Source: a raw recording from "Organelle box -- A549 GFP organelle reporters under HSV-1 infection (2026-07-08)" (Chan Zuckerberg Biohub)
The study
Live A549 human lung adenocarcinoma cells, each well carrying one GFP-tagged organelle marker, are left uninfected or infected with mCherry-tagged herpes simplex virus 1 (HSV-1) at MOI 3 and imaged on a spinning-disk confocal every 3 h.

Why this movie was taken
It is one of 32 infected fields (wells B1, C1) with the SEC61B marker, collected alongside 18 uninfected fields (wells A1, D1). It was not chosen for what it shows. This field is from well C1. Top left: GFP-SEC61B, marking endoplasmic reticulum, maximum projection that may not span the full cell depth. Top right: label-free phase, one plane. Bottom left: viral mCherry, which fills infected cells, one plane. Bottom right: Hoechst (DNA), one plane. There are 7 frames, at 0, 3, 6, 9, 12, 15 and 18 h after virus was added; 0.351 µm per pixel. Contrast is fixed, with gamma 0.7; the brightest parts can saturate. Bleaching, drift and focus are uncorrected. Cells can move, divide or detach unseen between frames, and fields of one well may overlap.

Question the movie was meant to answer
Do the ER reporter, cell shape, nuclear DNA stain and viral mCherry signal change over 18 h after virus addition and, if so, when and in which cells?

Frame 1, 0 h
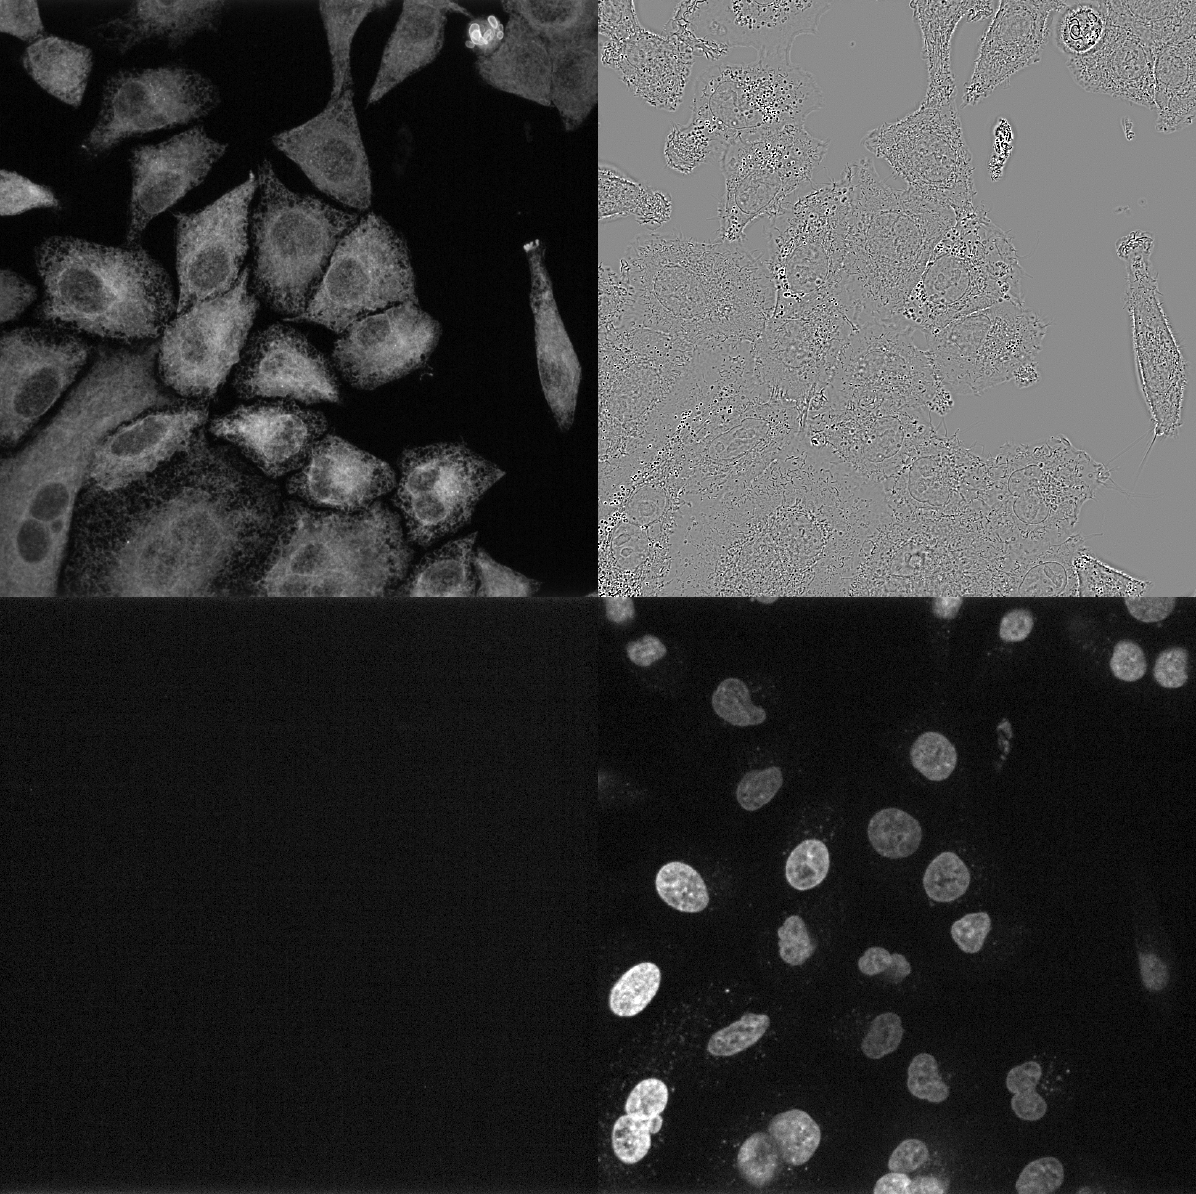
These A549 cells carry GFP on SEC61B, a subunit of the channel through which new secretory and membrane proteins enter the endoplasmic reticulum (ER). The marker follows a continuous membrane system: it rims each nucleus as the outer nuclear envelope, thickens beside it into dense perinuclear ER, and thins at the cell margins into a lacy tubular network. In other work, HSV-1 capsids dock at nuclear pores and release DNA into the nucleus, where replication compartments displace host chromatin. Viral glycoproteins are made at the ER, and new capsids bud through the nuclear envelope, so the experiment probes membranes and a nucleus that the virus depends on.

At 0 h the cells look uninfected by these readouts. No mCherry rises above background, as expected before viral genes are expressed; this does not show whether virions have bound or entered. Most cells are flat and spread, in a loose patch with open edges, and their chromatin is textured throughout the nucleus. The population is already uneven: several cells have lobed or multiple nuclei, reporter and Hoechst levels differ between cells, and a rounded, bright body and a shrunken fragment are probably dying or dead cells. These features precede any viral effect and set the baseline.

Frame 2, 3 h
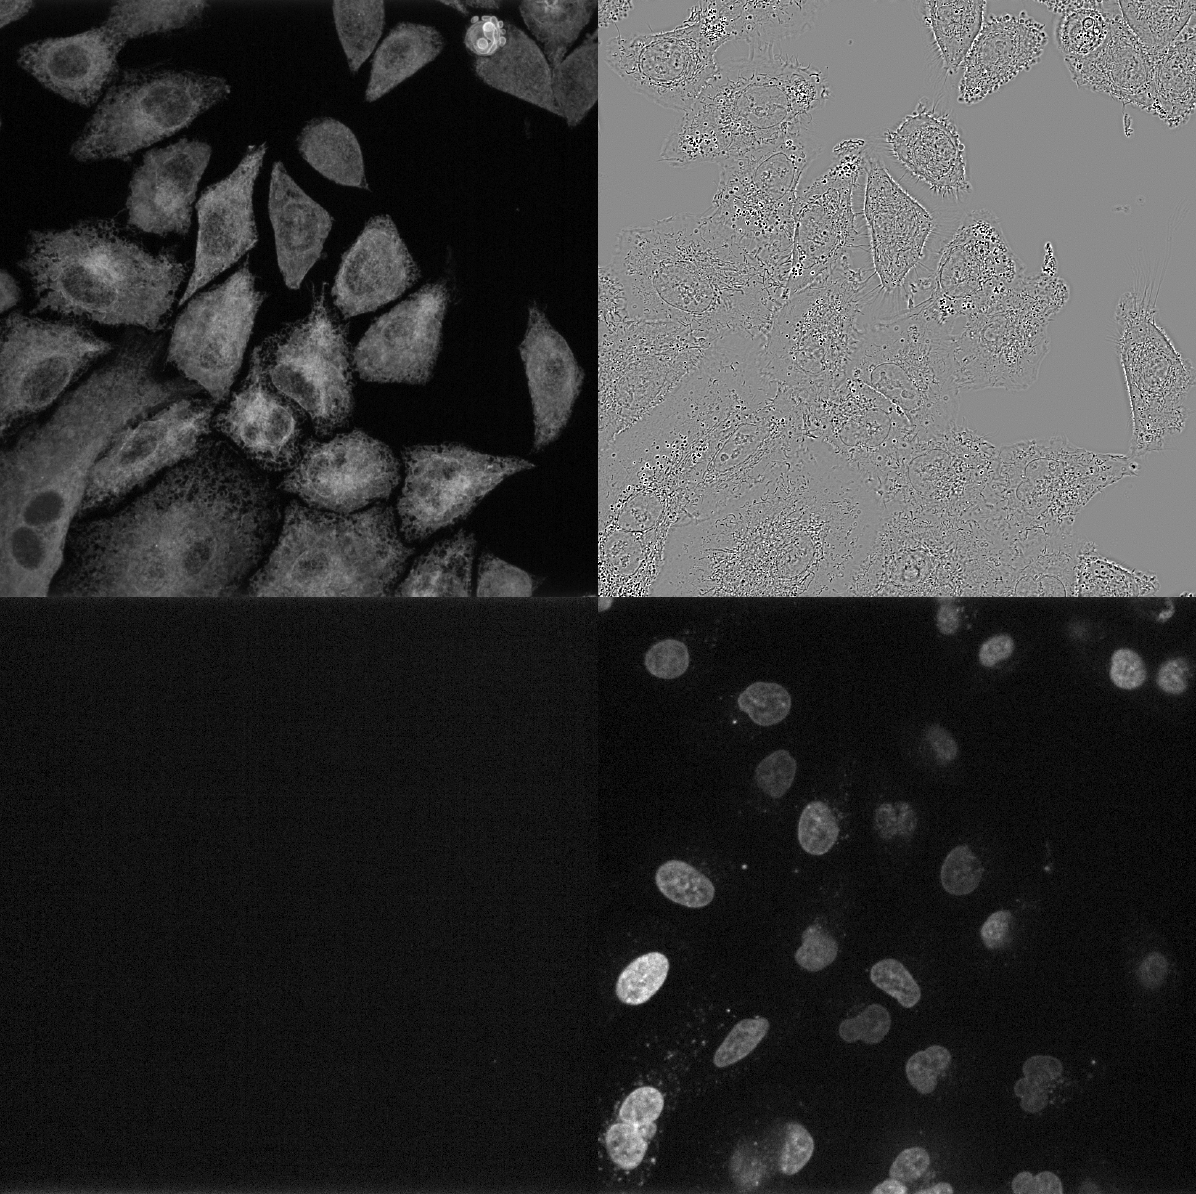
Several cells at the upper, open edge of the patch have pulled in their margins and loosened from their neighbours, while most cells deeper in the patch stay spread. Two cells that were broad and touching at 0 h are now compact and separated by gaps. Phase shows sharper borders and fine fibres left behind on the substrate, so these cells are retracting. Their ER has lost most of its lacy margin and looks more uniform, probably because the network is packed into a narrower, thicker cell. Hoechst is weaker across the field, as it is in uninfected fields over the same interval, so the loss says nothing about infection; nuclei rising out of the single plane may add to it.

No mCherry is detectable yet. The cells cover about the same area as at 0 h (58–59% of the field), whereas cells in three uninfected fields spread by 7–10 percentage points over these 3 h. Failure to spread is therefore linked to the infected wells and fits an early effect of the virus on adhesion or cytoskeleton, though no viral marker ties it to particular cells. Elsewhere the ER still forms nuclear rims and peripheral networks, and most in-focus nuclei keep their textured chromatin, so there is no clear sign of viral nuclear remodelling.

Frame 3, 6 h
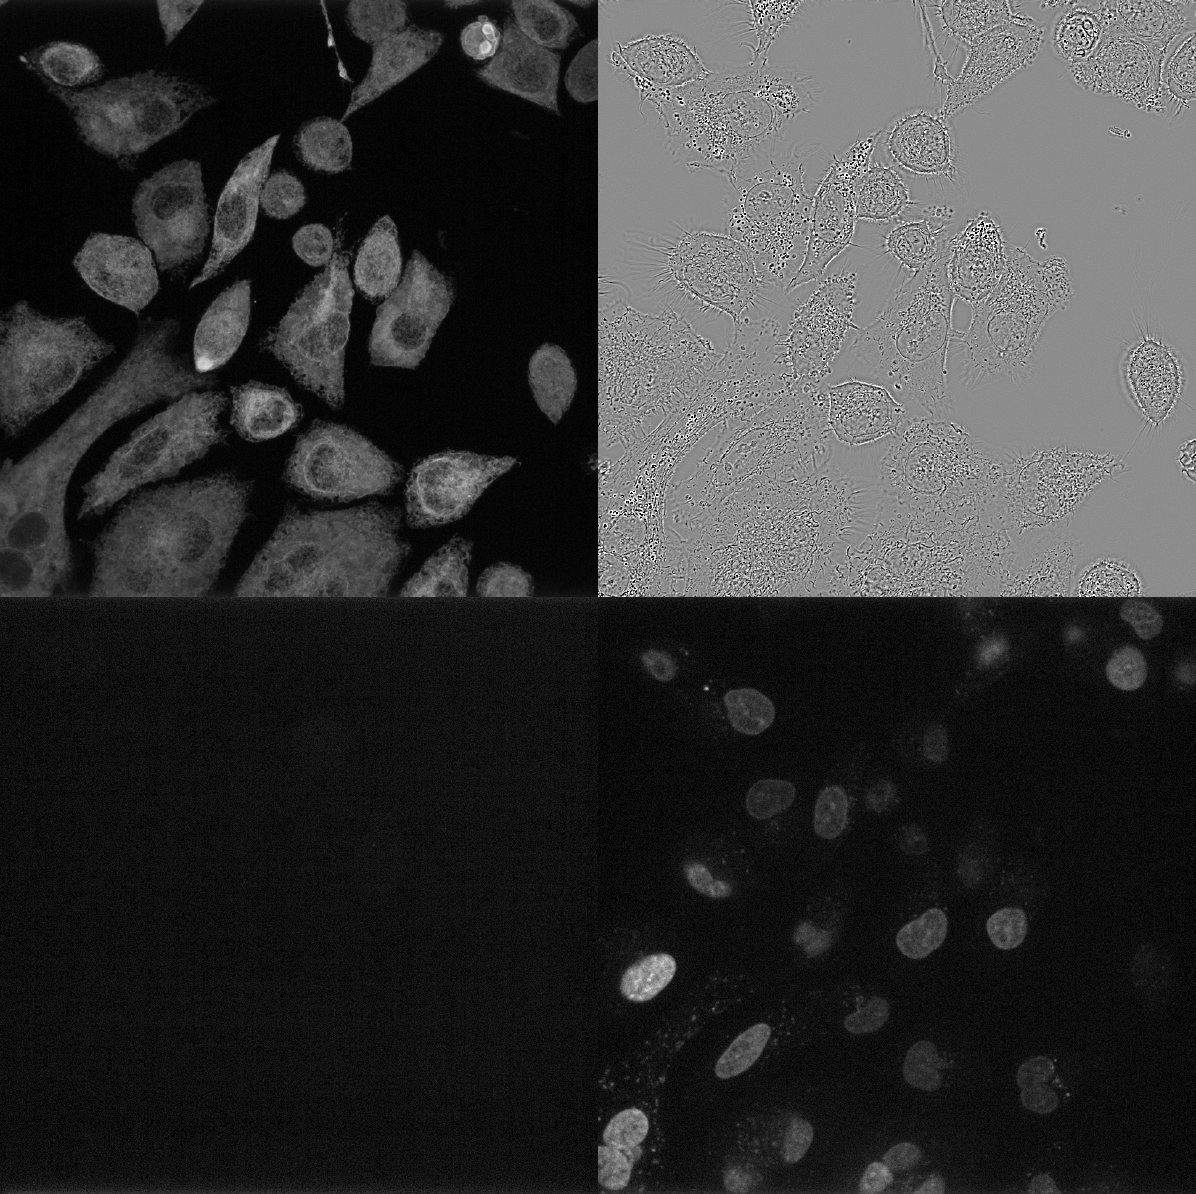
Retraction has now spread from the open edge into the patch, and cell cover has dropped from 58% to 46% of the field. Cells in uninfected fields kept spreading over this interval, while two other infected fields lost similar cover, so culture stress or local migration alone does not explain it; an early effect of HSV-1 on adhesion and cytoskeleton is more likely. A broad cell on the patch's left has contracted into a compact polygon ringed by fine retraction fibres; another is now a spindle with SEC61B concentrated at one tip, and the isolated cell has also rounded. Their lacy peripheral ER has largely been lost as the cytoplasm gathers inward, though several cells keep a clear nuclear rim. The largest cells deep in the patch still adhere broadly.

Two small round cells now lie near where one kite-shaped cell sat at 3 h, each with a small, dim nucleus. They are probably its daughters, so some of that cell's compaction may have been preparation for division.

Viral gene expression is only just reaching detection: after averaging out noise, a trace of mCherry fills two compact cells in the upper middle, one rounded and one oval, and is absent from most others. Contraction is thus far more widespread than the reporter. Some in-focus nuclei look smoother, but dimming and focus shifts prevent reading this as viral chromatin displacement.

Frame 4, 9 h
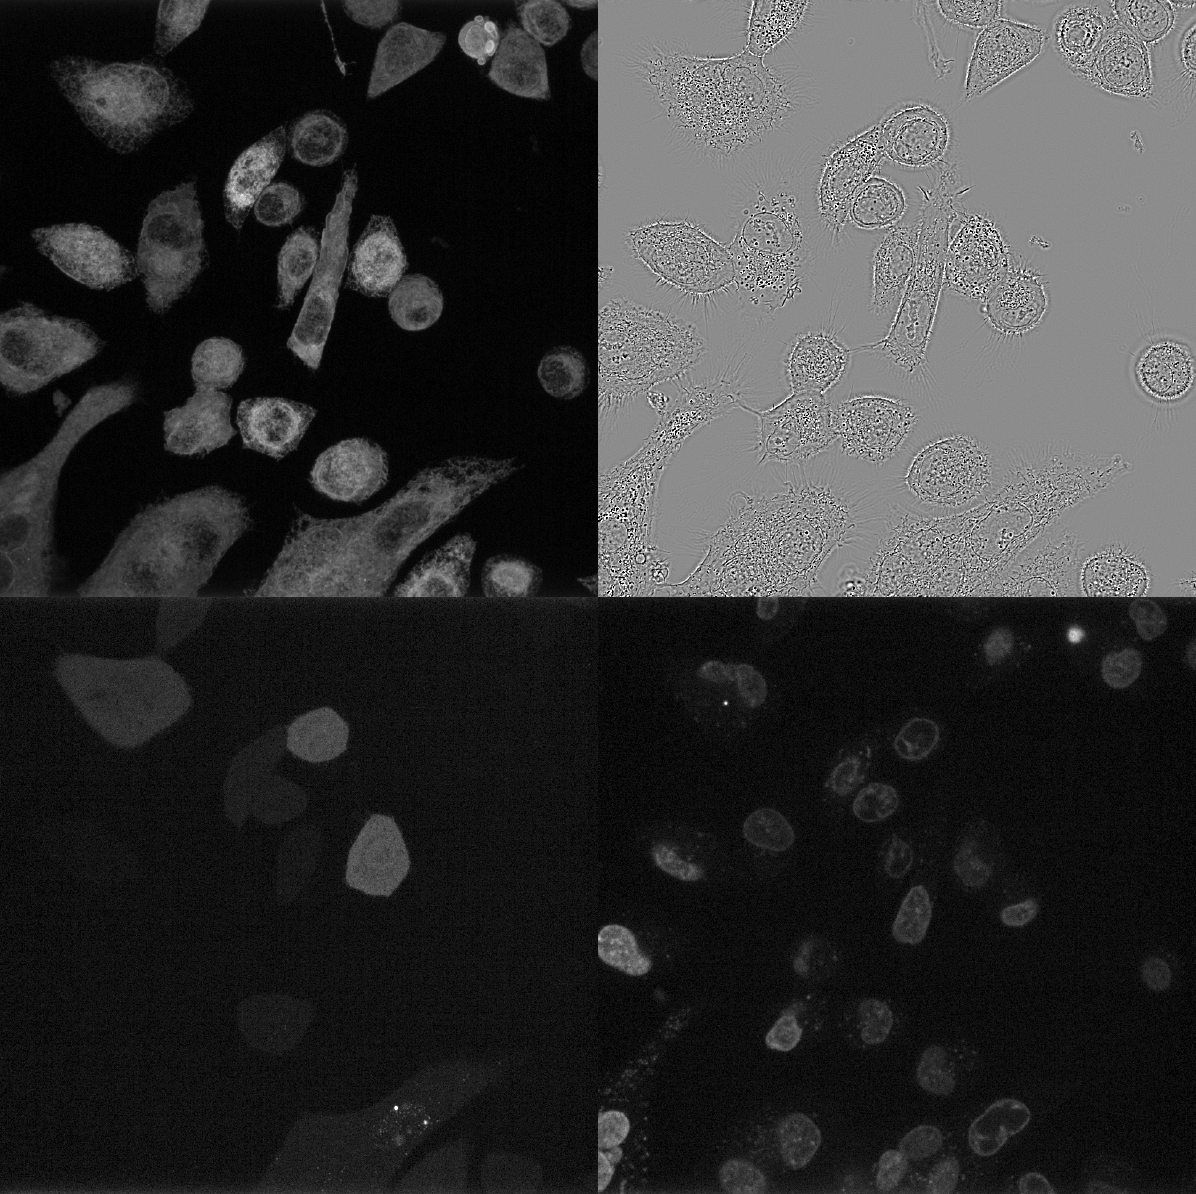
Viral gene expression has now become obvious: mCherry fills about ten cells to very different degrees. The two compact cells that carried a trace at 6 h are brightest; the others, including the broad cell at the upper left and the large cell at the lower edge, are dim. Cells probably differ in viral dose or in how quickly infection advances.

Infected cells also seem to be fusing. At 6 h the upper-left cell had a separate small rounded neighbour, and the large lower cell a separate triangular one. Each pair is now one body with continuous ER, even mCherry throughout and the nuclei of both, as expected if their cytoplasms have mixed. HSV-1 glycoproteins on the cell surface can drive such fusion (PMC8472851), though the merging itself fell between frames.

Some mCherry-positive cells show the first convincing nuclear change. In the bright rounded cell and over the bilobed nucleus brought in by the triangular cell, Hoechst outlines the rim around a darker interior, which fits replication compartments pushing chromatin outward. The large cell's other nuclei remain filled, so nuclei in shared cytoplasm are at different stages.

Retraction continues, with another broad cell now a ball and a central cell reduced to a narrow strip. Both lack clear mCherry, so rounding does not track reporter level. SEC61B still marks an ER mesh in positive cells, with no consistent infection-linked loss.

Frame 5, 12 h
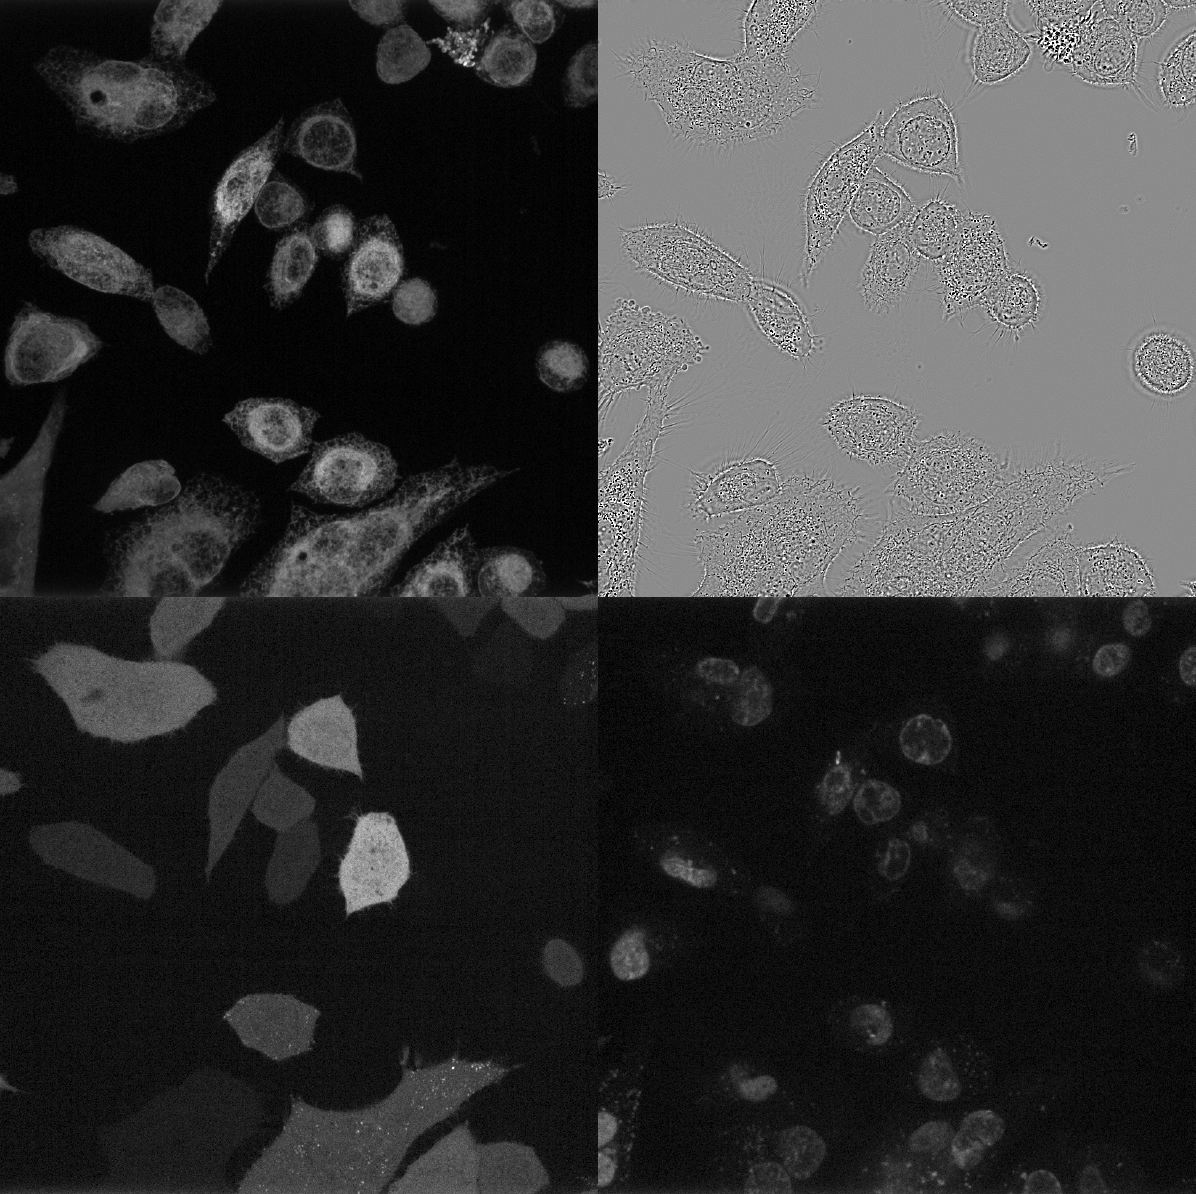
Viral gene expression is accelerating and recruiting more cells. The two cells brightest in mCherry at 9 h still lead, the fused upper-left and large lower cells have risen strongly, the spindle cell on the left has risen from a trace, and the isolated round cell now shows signal. The preserved ranking suggests infection follows a similar course with different start times or rates.

Individual cells can reverse their retraction, although the field as a whole does not: cover falls slightly to 34%, while uninfected cells continue to fill their fields. The rounded mCherry-positive cell has flattened into a kite, and an mCherry-negative ball beside the large lower cell has respread with a lacy ER. Meanwhile the strip-shaped cell has contracted into a small compact cell with a first trace of mCherry. Of two joined negative cells left of centre, only one body remains, so one has been lost or the two have merged.

SEC61B still forms nuclear rims and peripheral networks in positive cells, so the ER persists despite viral expression. In the kite-shaped cell, the nucleus looks larger, with Hoechst patches along its rim, supporting chromatin displacement; the bilobed nucleus in the large lower cell looks less hollow, perhaps because of focus.

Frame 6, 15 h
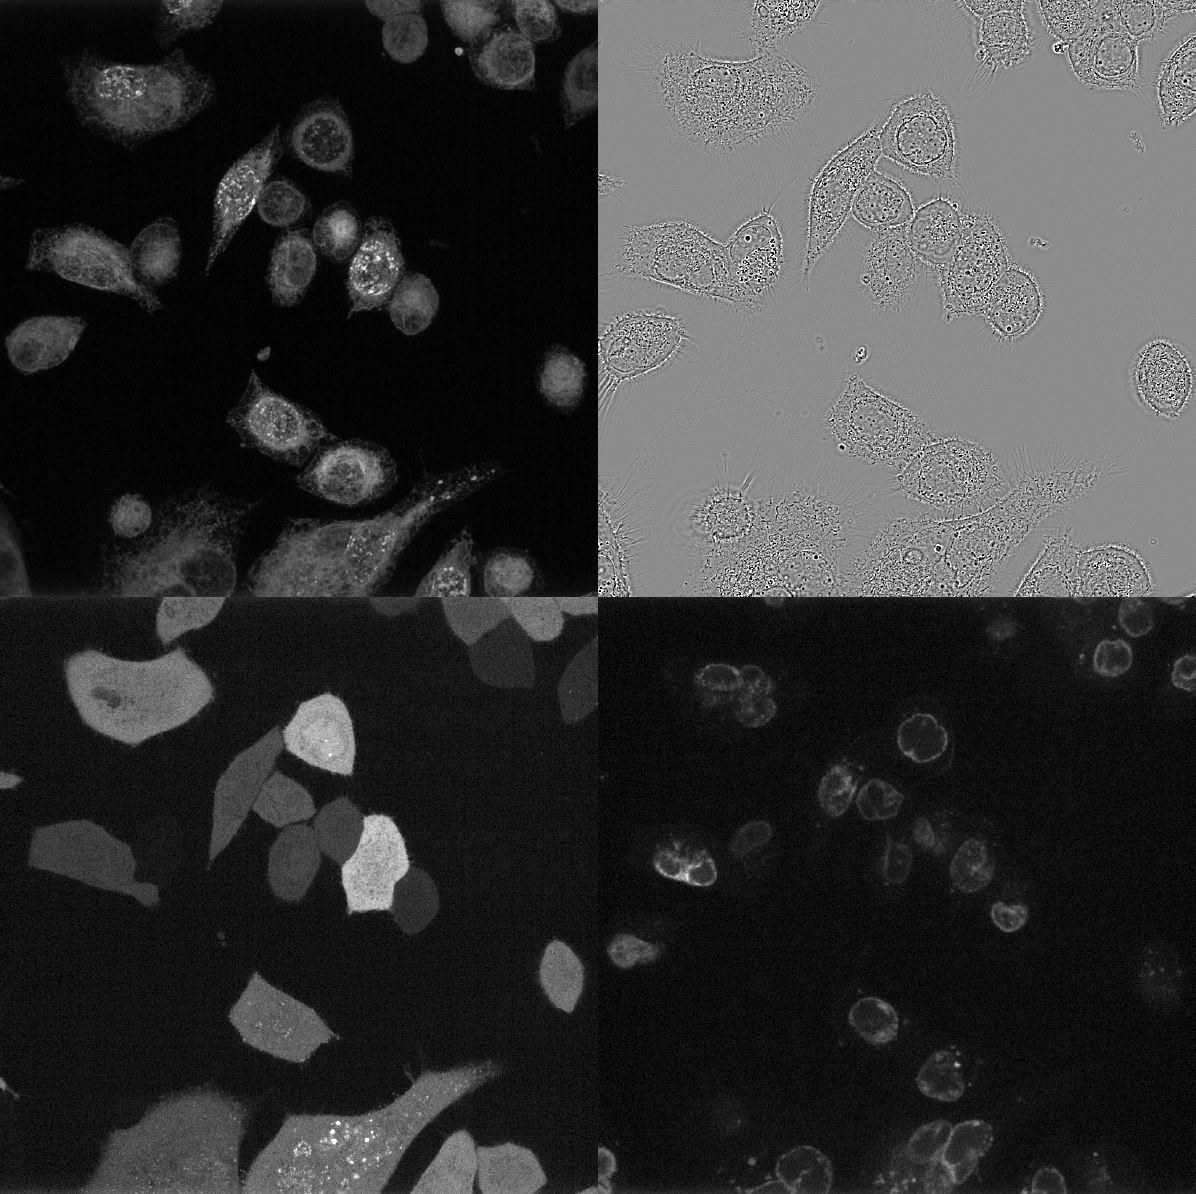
The ER and nuclear envelope are now visibly reorganizing in infected cells. SEC61B has gathered into bright puncta over the nuclei of several mCherry-positive cells, including the brightest central cell, the spindle beside the kite-shaped cell, and both fused cells. In each fused cell the puncta sit mainly over one nucleus, apparently the one brought in by the smaller partner, so the change follows the state of the individual nucleus. Peripheral mesh survives. Uninfected fields show no such nuclear clusters at this age. The puncta may be nuclear-membrane folds or ER clusters linked to viral egress, but the projection cannot place them within the nucleus.

Host chromatin displacement is clearer and more widespread: Hoechst forms thin rims around dark interiors in the kite-shaped cell, the dim left-hand cell and the large lower cell, so the bilobed nucleus's fuller 12 h look was probably a focus effect. An mCherry-negative cell touching a positive, punctate neighbour also has chromatin drawn to the rim, though it lacks clear puncta. Hollowing with dim or undetectable mCherry means reporter level is an imperfect measure of viral stage.

Infection keeps recruiting cells: the broad cell at the lower left has brightened sharply. In the large lower cell, mCherry now fills bright vesicle-like bodies, perhaps lysosomes; smaller ones appear in the compact cell above it. Another negative cell nearby has rounded, again separating shape from reporter.

